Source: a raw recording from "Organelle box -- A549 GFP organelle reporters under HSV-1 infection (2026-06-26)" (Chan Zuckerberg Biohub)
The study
Live A549 human lung adenocarcinoma cells, each well carrying one GFP-tagged organelle marker, were left uninfected or infected with mCherry-tagged herpes simplex virus 1 (HSV-1) at MOI 3 and imaged on a spinning-disk confocal.

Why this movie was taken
It is one of 32 infected fields (wells B1 and C1) for the NPM1 marker, with 9 uninfected fields (well A1) as control; it was not chosen for what it shows. This field is from well C1. Top left: GFP-tagged NPM1, a nucleolus marker, as a maximum projection that may not span the full cell depth. Top right: label-free phase reconstructed from brightfield, one plane. Bottom left: viral mCherry, which fills infected cells, one plane. Bottom right: Hoechst (DNA), one plane. Seven frames, at 0, 3, 6, 9, 12, 15 and 18 h after virus was added; 0.352 µm per pixel. Cells can move, divide or detach unseen between frames. Fluorescence is shown with gamma 0.7 and fixed contrast, and the brightest parts can saturate. Bleaching, drift and focus are uncorrected. Fields of one well may overlap.

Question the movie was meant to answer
No specific question is stated; the movie can be used to ask whether, when and in which cells the NPM1 signal, DNA stain, cell shape and viral mCherry change over 18 h.

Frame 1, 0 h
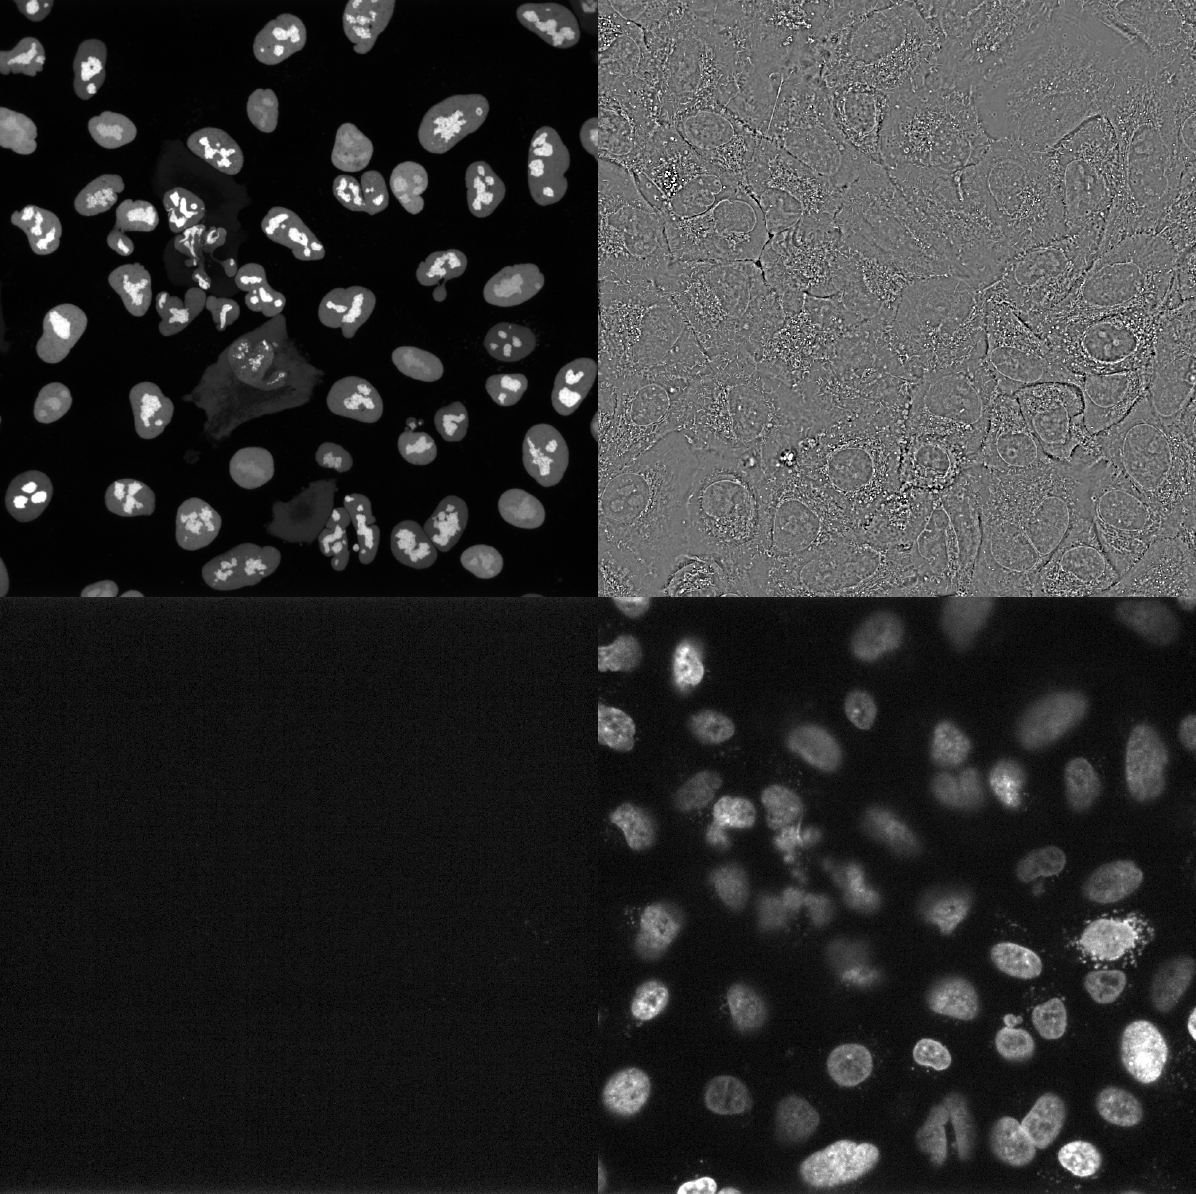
These A549 lung carcinoma cells are still in their pre-infection state, with working nuclei that HSV-1 has not yet visibly changed. NPM1 is an abundant, mobile protein that concentrates in the nucleolus's granular outer region, where ribosomal subunits are assembled, and exchanges with a dilute pool in the nucleoplasm. Most nuclei show this as bright, lobed nucleoli on a dimmer background, as expected of growing tumour cells making many ribosomes. A minority have only faint nucleoli against a relatively bright nucleoplasm, so cells differ before any viral effect.

The cells form a flat, nearly continuous sheet, and Hoechst fills most nuclei fairly evenly. Some abnormalities are already present: a group of lobed or fragmented nuclei, small nuclear bodies that are probably micronuclei, and a few cells with NPM1-GFP spread through the cytoplasm, perhaps from a damaged nuclear envelope or recent division. None can be credited to the virus at this time.

No cell has viral mCherry above background, as expected before viral genes are expressed. In other work, HSV-1 replicates its DNA in the nucleus, pushes host chromatin outward and redistributes nucleolar proteins. This experiment asks whether NPM1 and DNA reorganise here, and whether that tracks with mCherry.

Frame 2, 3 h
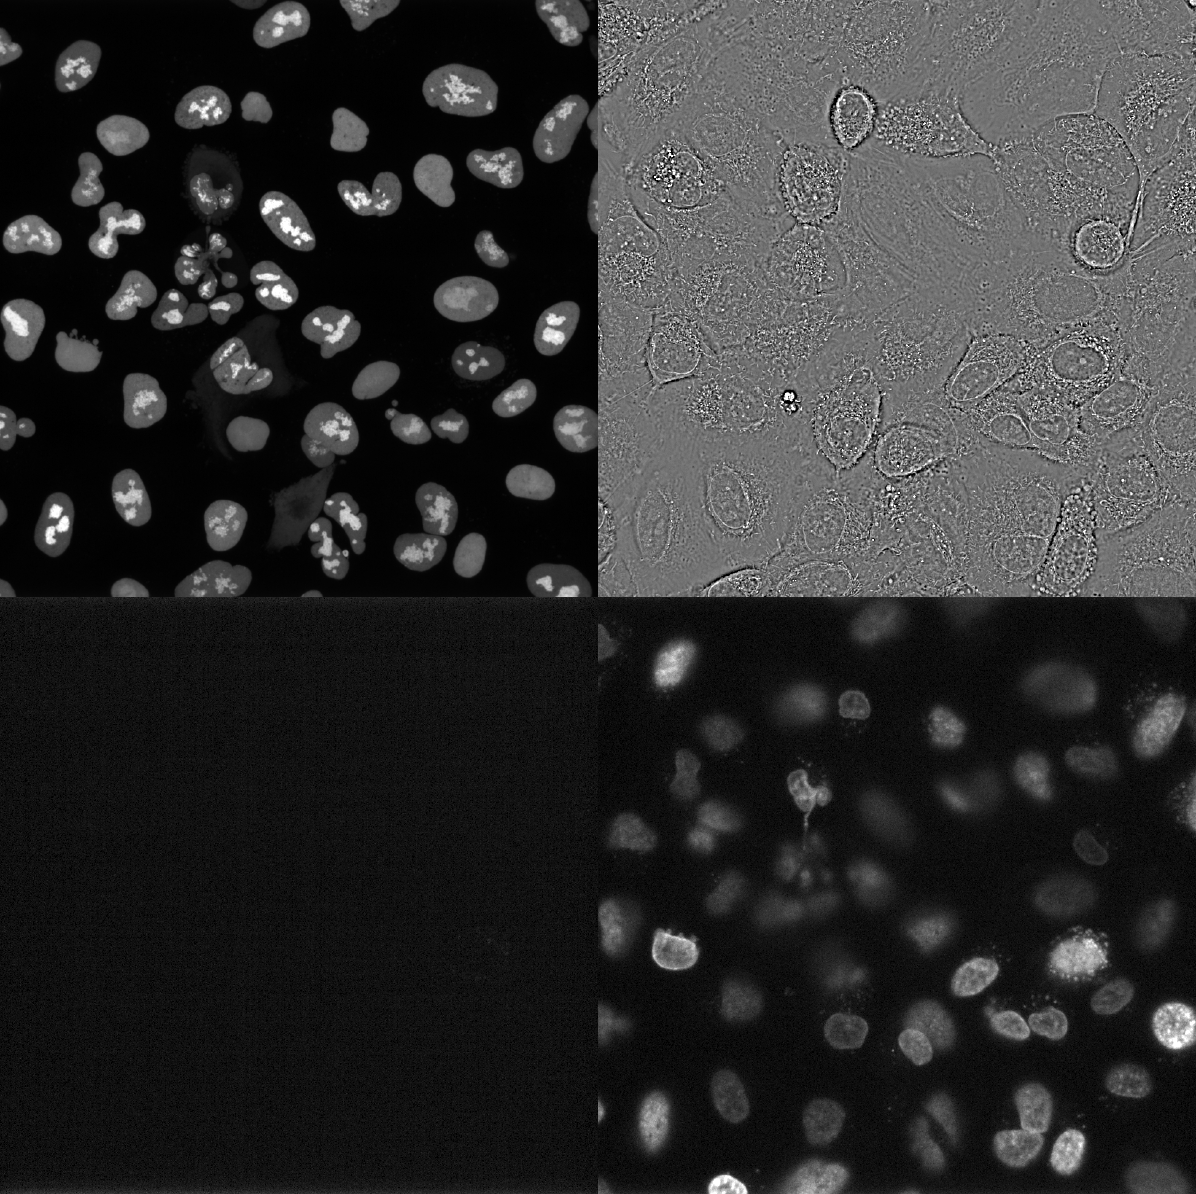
A subset of cells has lost nucleolar NPM1, while most still hold it in bright, lobed nucleoli. About six of some fifty nuclei are now almost uniformly filled with NPM1-GFP, and some appear to be those with only faint nucleoli at 0 h, so the marker has probably moved from nucleolus to nucleoplasm. Three uninfected fields at the same time point have no such interphase nucleus, so early HSV-1 proteins are the likelier cause; in other work the viral protein UL24 alone disperses NPM1 (PMC3019417). Reduced ribosomal RNA synthesis or stress remains possible in any one cell. No cell has clear mCherry yet, so none can be called infected, although early infection may precede detectable reporter.

A few cells have rounded or contracted in phase, and one diffuse-NPM1 nucleus has small blebs and a brighter Hoechst rim; this may be chromatin moving outward, but most nuclei do not show it.

In one cell with cytoplasmic NPM1, the cytoplasm has dimmed to roughly half while the nucleoplasm has brightened, suggesting re-import after division or envelope repair. Near the lobed nuclei, a Hoechst-stained thread joins two nuclear masses, probably a chromatin bridge from faulty division rather than a viral effect.

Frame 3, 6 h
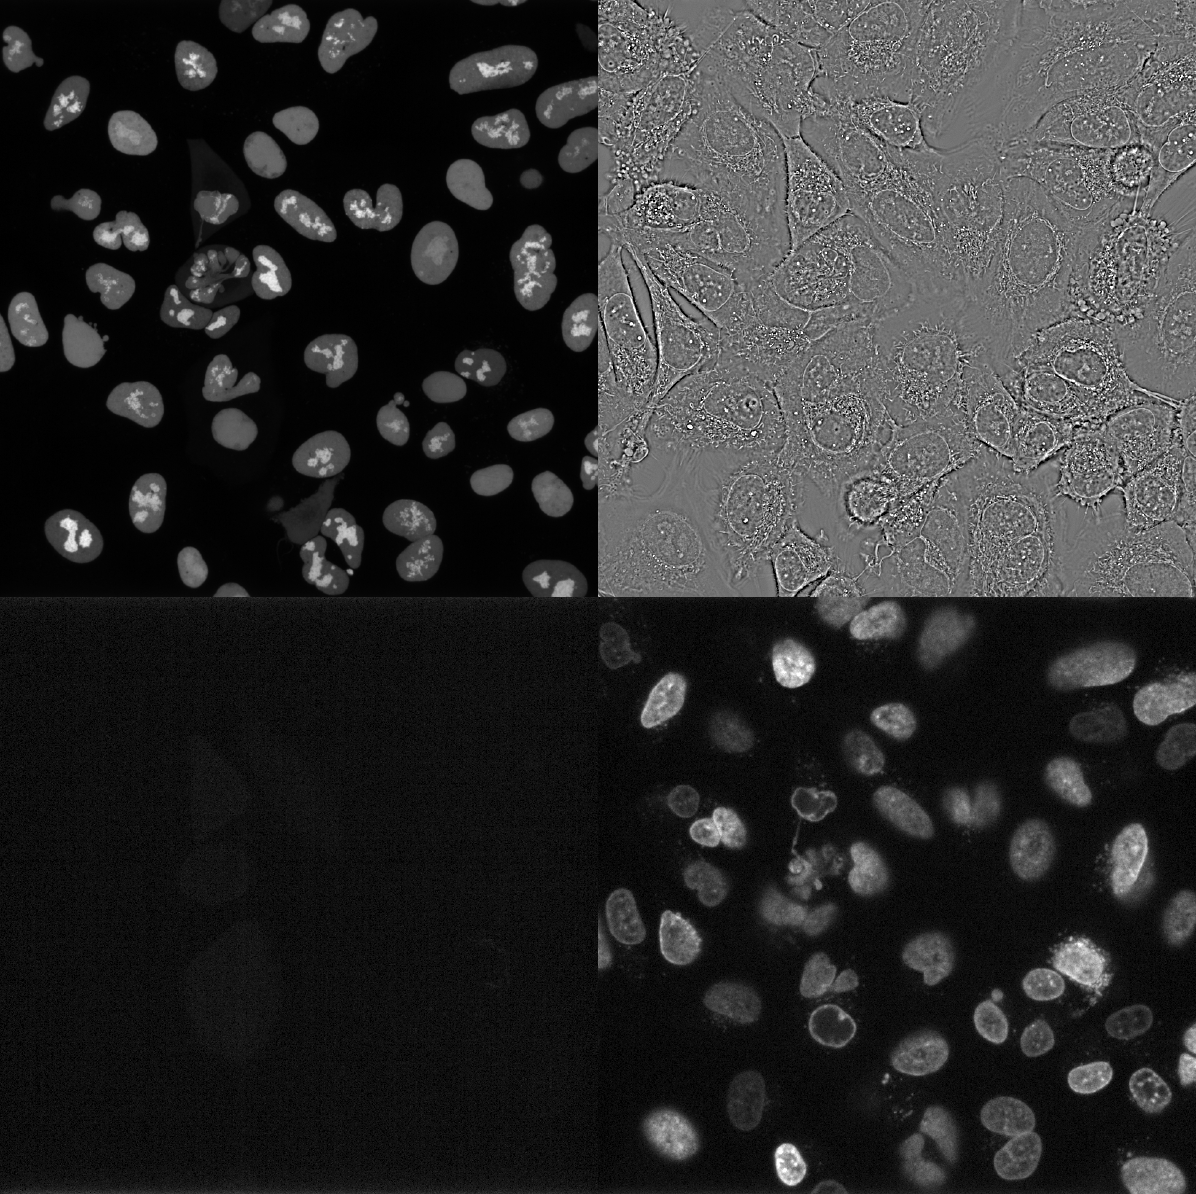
HSV-1 gene expression has now become detectable: faint mCherry fills four neighbouring cell outlines, the fourth an elongated one fainter than the rest. Two cover the nuclei joined by the chromatin bridge, so incomplete division may have let these cells share virus or viral protein. Brighter NPM1-GFP elsewhere gives no such signal, arguing against bleed-through.

Host chromatin has reorganised in the same group. In the third outline, a diffuse-NPM1 nucleus that had a modest Hoechst rim at 3 h is now a hollow shell, and one bridged nucleus also has a thin rim. This fits viral replication compartments expanding and pushing chromatin outward, though they are not labelled here.

NPM1 follows a looser pattern. Both bridged cells keep nucleolar strands despite mCherry, while most of the eight or so diffuse-NPM1 nuclei, slightly more than at 3 h, lack mCherry. NPM1 dispersal is therefore not simply a readout of visible infection. Uninfected fields hold no comparable interphase nuclei, so infection still below the mCherry limit is the likelier explanation, with stress possible in single cells. Cytoplasmic NPM1 in the third outline has dimmed, again suggesting re-import.

The sheet has begun to open: several cells have narrowed, and the first small gaps separate neighbours.

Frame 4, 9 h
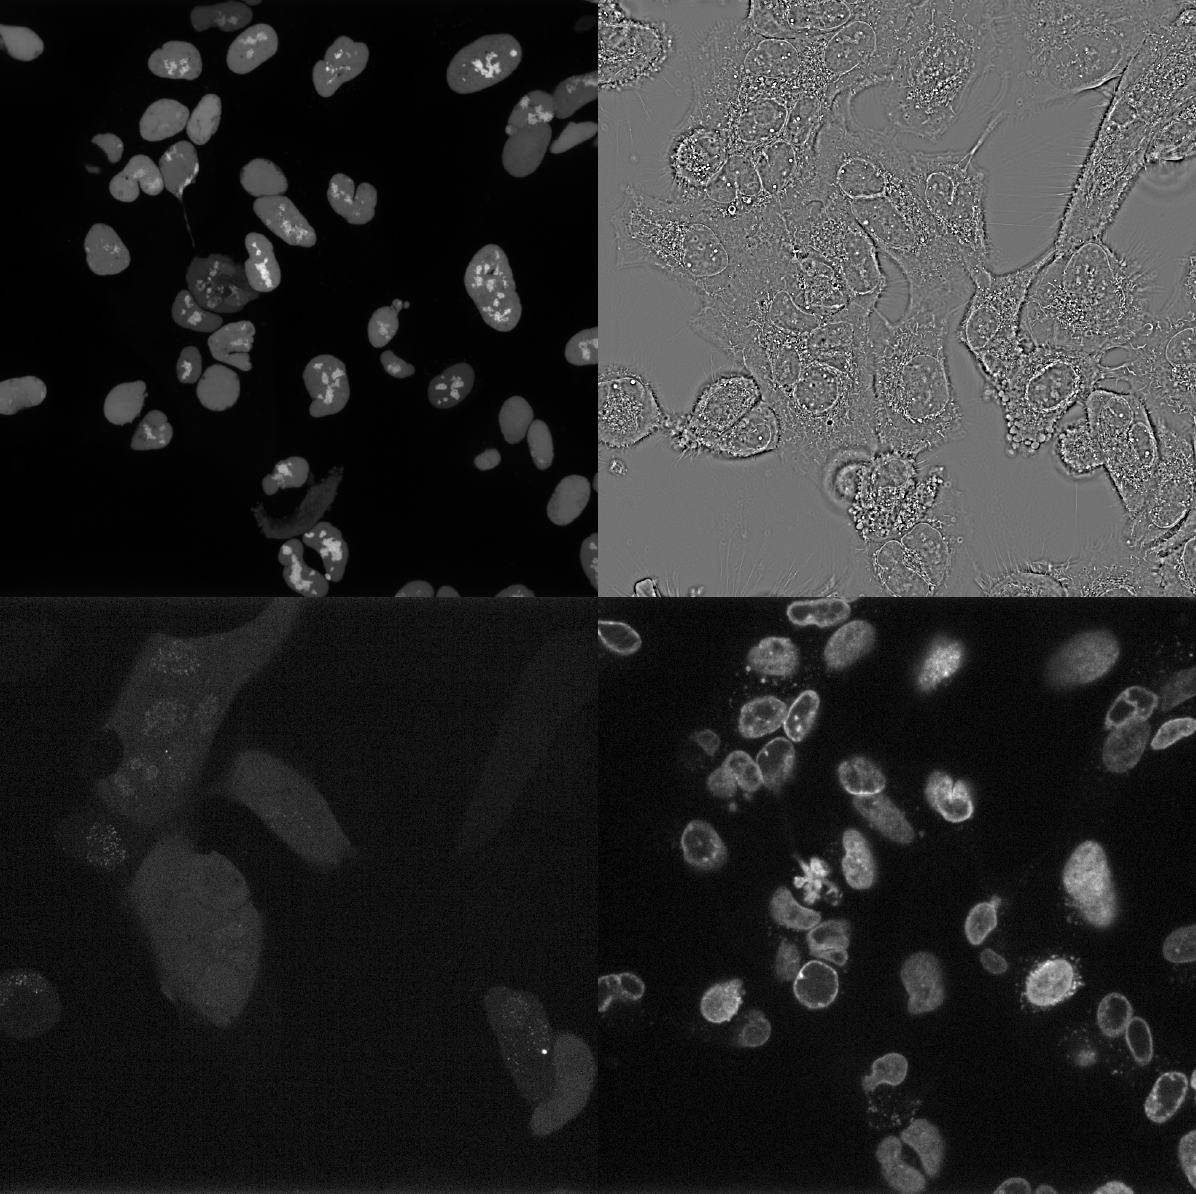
Infection has become widespread, with viral gene expression and nuclear reorganisation now overlapping more closely. mCherry fills many more cells and forms nuclear grains or rings in several, perhaps where viral protein gathers at replication or assembly sites. Many of these nuclei show marginated chromatin as Hoechst rims, and several hold diffuse NPM1 with few or no nucleoli, which supports early infection as the cause of some earlier diffuse nuclei.

Nucleolar loss is uneven. In one elongated outline, a nucleus with a hollow Hoechst shell keeps NPM1 clumps beside one with diffuse NPM1 and nearly even Hoechst. One blebbed, diffuse-NPM1 nucleus still lacks clear mCherry. Two large outlines each hold about five or six nuclei, through fusion or tight packing; fusion would spread mCherry to nuclei at different stages and could explain this mixture.

Cells have pulled together, leaving about a quarter of the field bare and retraction fibres behind, consistent with virus-induced loss of adhesion.

The bridged nuclei have moved apart, stretching one into a teardrop with an NPM1-positive thread. Its multi-lobed partner has changed abruptly: its chromatin has condensed into a bright, ragged Hoechst cluster, and NPM1-GFP now spreads through its cell body. Uninfected mitotic cells also combine condensed DNA with whole-cell NPM1, so attempted mitosis or nuclear collapse could explain it.

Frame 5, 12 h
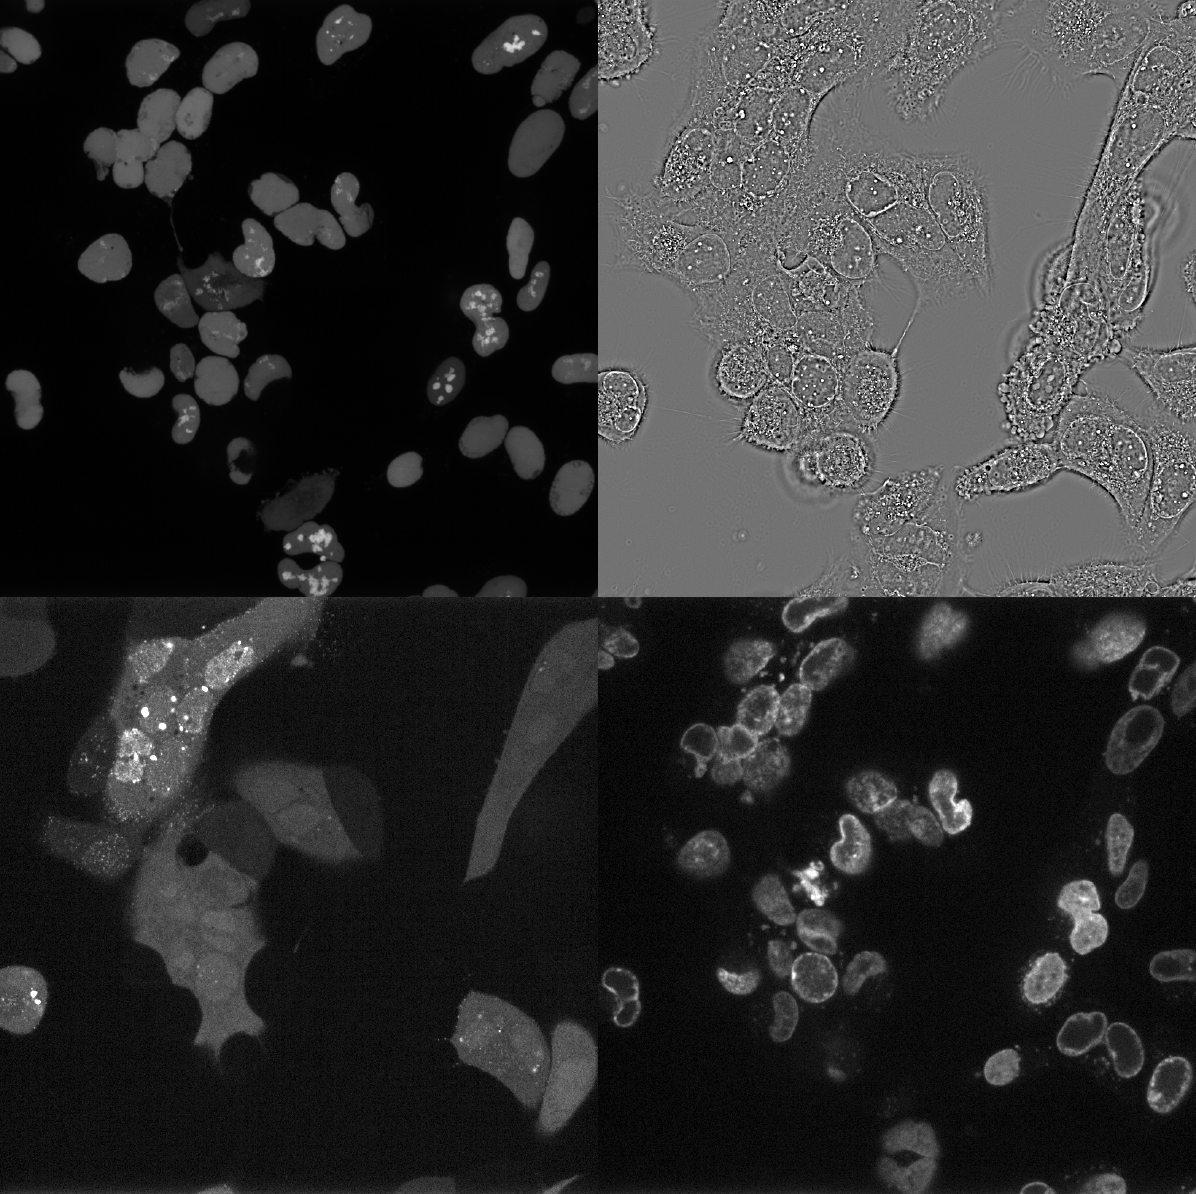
Infection has moved into strong viral gene expression, and nucleolar disruption has advanced with it. mCherry has risen sharply, most of all in the cells on one side of the bridge, where dense grains now fill several nuclei and large bright bodies have appeared. These are probably accumulations of viral protein, perhaps at assembly sites, though the tagged protein is not specified.

Nuclei in this group that still held nucleolar clumps at 9 h are now nearly uniform for NPM1, and others show only shrunken strands. mCherry-negative cells, including the closely apposed pair of nuclei, keep large bright nucleoli, which strengthens the link with infection. The two nuclei of the elongated outline have converged by opposite routes: the one already diffuse for NPM1 has now gathered Hoechst into a rim, while the one that was already a hollow shell has now lost its NPM1 clumps. Margination and NPM1 dispersal therefore have no fixed order. Another infected nucleus has NPM1-poor pits at its edge, consistent with exclusion by marginated chromatin.

Cells have retracted further. Several rounded cells with indented nuclei have little mCherry, so stress, early infection or neighbour contraction could explain them. The NPM1-positive thread persists, and its multi-lobed end stays condensed with NPM1 throughout the cell, longer than an ordinary mitosis would be expected to last.

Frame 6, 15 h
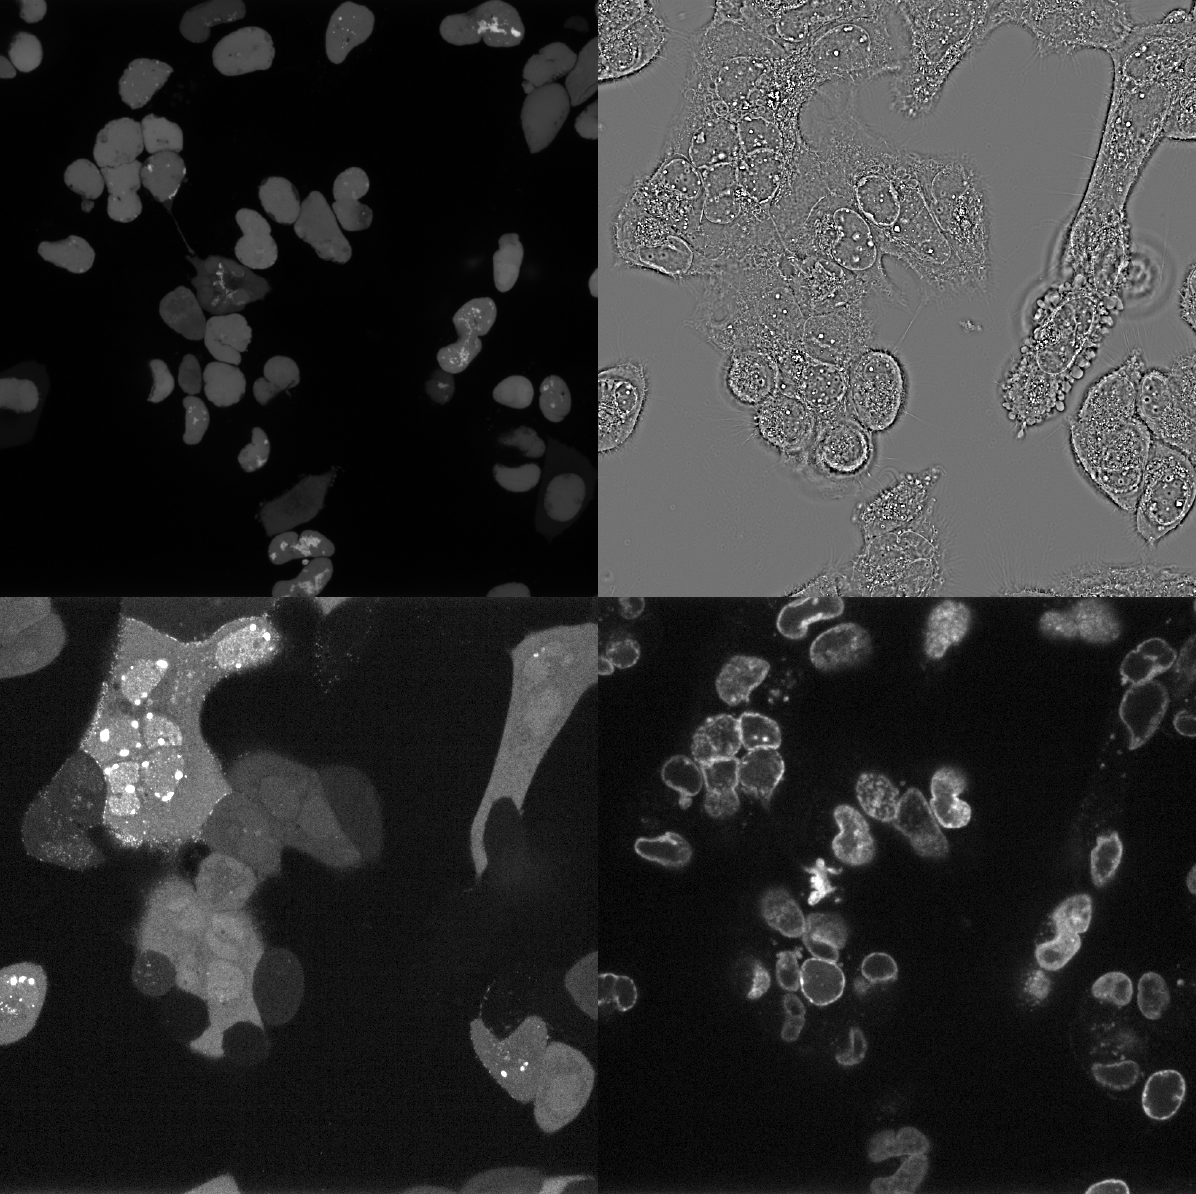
HSV-1 has moved further into its late stage. In the brightest group, mCherry fills one nearly unbroken outline around at least six granular nuclei, which strengthens the case for cell fusion over tight packing. Large mCherry bodies have multiplied at or around these nuclei, and new puncta line the outline's edge, perhaps viral particles reaching or leaving the surface. Hoechst there has moved from patchy texture into clearer rims.

Two strongly infected cells away from this group now have a faint NPM1-GFP haze in the cytoplasm, absent at 12 h. In one it is still about a tenth of the nuclear signal. Their Hoechst rims remain, so this suggests a leaky nuclear envelope or failing import rather than gross nuclear collapse. The even brighter fused group lacks the haze, arguing against mCherry bleed-through.

More nuclei, including the kidney-shaped one near the bridge, have lost their NPM1 clumps, while the mCherry-negative apposed pair keeps them. In blebbing cells without clear mCherry, a bilobed nucleus, a single oval at 9 h, has thinner, broken nucleoli, and its neighbour, which had compact bright clumps at 12 h, shows only a small remnant. Stress, dying or early infection could explain them.

